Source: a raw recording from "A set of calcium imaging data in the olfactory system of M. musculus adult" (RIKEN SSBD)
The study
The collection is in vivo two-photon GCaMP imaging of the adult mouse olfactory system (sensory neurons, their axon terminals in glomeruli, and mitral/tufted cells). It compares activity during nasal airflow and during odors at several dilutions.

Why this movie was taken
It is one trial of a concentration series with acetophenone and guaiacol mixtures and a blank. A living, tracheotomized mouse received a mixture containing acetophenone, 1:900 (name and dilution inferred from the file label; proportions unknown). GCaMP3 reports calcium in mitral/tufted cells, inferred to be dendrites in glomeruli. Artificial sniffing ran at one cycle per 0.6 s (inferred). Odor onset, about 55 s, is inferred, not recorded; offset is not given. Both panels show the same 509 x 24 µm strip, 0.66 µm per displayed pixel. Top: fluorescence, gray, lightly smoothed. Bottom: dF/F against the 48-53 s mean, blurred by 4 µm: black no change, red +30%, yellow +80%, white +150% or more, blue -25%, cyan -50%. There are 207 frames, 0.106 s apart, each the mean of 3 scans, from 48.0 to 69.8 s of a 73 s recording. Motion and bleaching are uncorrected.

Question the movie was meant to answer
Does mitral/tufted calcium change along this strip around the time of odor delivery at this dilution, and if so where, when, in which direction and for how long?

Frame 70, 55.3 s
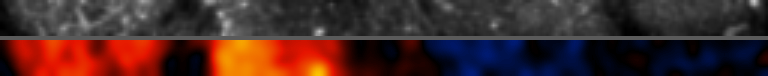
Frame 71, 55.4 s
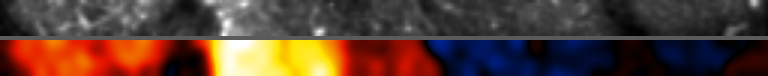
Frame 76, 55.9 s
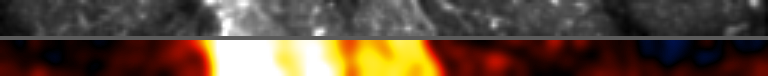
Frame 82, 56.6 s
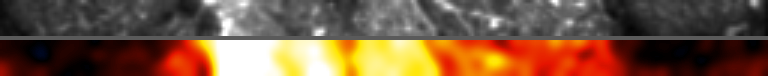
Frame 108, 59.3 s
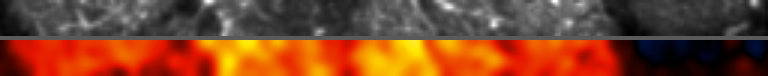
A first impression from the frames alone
The same tufts respond twice: an adapting first phase, near-baseline silence, then an abrupt second phase that barely adapts. Seen: the tufts burst at 55.3 s and exceed +150% in part. Their sniff crests then slide to about +70% by 61 s and calcium is near baseline at 61.8-62.4 s. At 62.5 s they jump from about +14% to +60% within one frame, build over three sniffs and still swing between about +65% and +108% at 69.8 s. From the notes: the second phase recurs with 1:2700 acetophenone and 1:8100 guaiacol but not without odor. GCaMP3 decay cannot hold this level for seven seconds. The two phases also differ in adaptation although the tufts are the same. Inference: receptor neurons may have been driven toward adaptation or depolarization block and then worked again as odor thinned. A second, weaker odor exposure after the line switched is an alternative, as is a rebound or relief of periglomerular inhibition. The silent gap fits poorly with smooth recovery at falling concentration, because that should raise the response without a pause. This is one trial at this dilution.

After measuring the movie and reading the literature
One glomerulus fires again after odor stops
In one mouse, in three of four odor trials and not in the no-odor trial, one strongly responding patch of the olfactory bulb missed a single sniff when the odor supply apparently closed and then fired again with every sniff for over seven seconds; leftover odor is the likeliest cause but was not measured.

What is missing comes first: no odor or flow trace, no receptor-axon imaging and no repeat trials exist, so the cause is untested.

What is seen: in one strip of one mouse, mitral/tufted calcium in one territory rises at odor onset, misses exactly one sniff after the odor supply apparently closes, and is then driven again by every sniff until the excerpt ends. This occurs in 3 of 4 odor trials and not in the 1 blank. Here dF/F falls from a clipped 141% to -3% at 62.3 s, jumps from 15 to 61% in one frame and reaches 123%. All 21 of 21 bins across the territory take part, without lateral drift. Averaging, blurring and excerpting cannot create it, though clipping hides the first peak and the excerpt hides the end.

Two parts of the first reader's account shrink. The near-silence is one undriven sniff with a 0.4-0.6 s decay, and in the other two trials calcium stays 15 and 6% above baseline. The contrast between an adapting first and a steady second phase holds in 1 of 3 trials: -18.2 v -2.7 %/s here, but -5.9 v -5.0 and -6.6 v -3.7 elsewhere.

In guaiacol 1:300 the same territory collapses during odor, stays below baseline, and only starts to recover near 69 s. That fits output failing at high dose, but it is one trial, of the other odor, and output dendrites cannot separate receptor block, receptor adaptation and glomerular inhibition.

I favour lingering weak odor. The second phase needs each sniff; its crests lie within 28 ms of the pre-odor phase, whereas late-odor crests come 62-109 ms early. Its size after acetophenone 1:900 resembles the late response to 1:2700, while a less responsive neighbour is silent. Against any dose-graded recovery, the restart lag is 1.06, 1.06 and 1.16 s, and always one missed sniff. A valve flush followed by odor-laden air explains that at least as simply. During the missed sniff other territories respond above baseline in 2 of 3 trials and not in guaiacol 1:8100, so air moved in those two, but this does not show that odor was present. A network rebound is less likely but not excluded. A neighbour's unmodulated plateau after offset is unexplained.

The nearest paper opened, PMC11908152, reports mitral/tufted glomeruli whose output falls at high concentration. The restart after offset was not in the passages read. Its source article and several older adaptation papers could not be opened. The result is real and worth an odor detector trace, which could make it ordinary.

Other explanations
(a) Delivery step (about 30%; overlaps the best in needing odor after 62 s): closing the valve gives one sniff of clean air, then odor-laden air returns as a second, weaker exposure. For: miss of exactly one sniff in 3 of 3 trials over two odors; in Gua 300, D misses the 61.93 s sniff and C the two at 61.3 and 61.9 s, and both resume at 62.5 s. Against: in Acp 900, C (rise 24% v baseline maximum 17%) and E (20 v 7%) respond in the missed sniff; in Acp 2700 E does (15 v 10%) but C does not exceed baseline; in Gua 8100 neither does. So air moved in 2 of 3, but that is not proof of odor.
(b) Post-odor network rebound or disinhibition (about 15%). For: fixed one-sniff delay; E responds only after acetophenone ends; B's rise in the missed sniff is 0, below its ordinary airflow response of about 10%. Against: over 7 s of sniff-locked drive near odor size.
(c) Amplified airflow response alone (about 4%). For: phase matches pre-odor sniffs. Against: sits on a raised level and far exceeds airflow modulation.
(d) Artefact (about 1%): drift, clipping, splicing, indicator decay; see tests in checks.

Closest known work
Nearest opened: PMC11908152 (passages). Nearly half of M/T glomeruli in awake mice rise then fall with concentration, more so in sensitive ones, attributed to inhibition. Same: output failing at high dose. Differs: they say the fall is not rapid adaptation; no post-odor second phase in the passages. Left as new: the two-episode pattern with a one-sniff miss, if not a delivery effect.
PMC8474650 (passages): M/T adaptation to repeated odor pulses with relatively stable receptor input; recovery time left open. Differs: no restart after offset.
PMC6397952 (passages): M/T cells signalling concentration decrements between sniffs, likened to OFF cells. Differs: spikes, concentration steps, no silent sniff in the passages.
PMC3578271 (passages): transient OFF responses, but in juxtaglomerular neurons.
PMC8059884 (passages): glutamate input outlasting odor in some glomeruli, with slow return, not gap and restart.
Not openable: PMC6666444 (Lecoq 2009), PMC3098702, PMC3761593, PMC2269541. Priority is unsettled.

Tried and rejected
Drift, ceiling, repeated frames: none makes phase 2. Colour clipping at +150% hides only the first peak. Indicator decay: B reaches -3% before restart and is re-driven each sniff. Averaging: 3 scans per frame and a 4 µm blur limit timing to 0.1 s and smear edges, but cannot make a 7 s response in 21 of 21 bins; the 48.0-69.8 s excerpt hides when phase 2 ends, and whether Gua 300 recovers fully. Dose-graded gap among weaker trials: not found. Different adaptation in the two phases as a general rule: fails in 2 of 3. My earlier statement that A also responds in the missed sniff is withdrawn: rise 4%, baseline maximum 12%. Acp 1:300 not in the list; last searches refused.

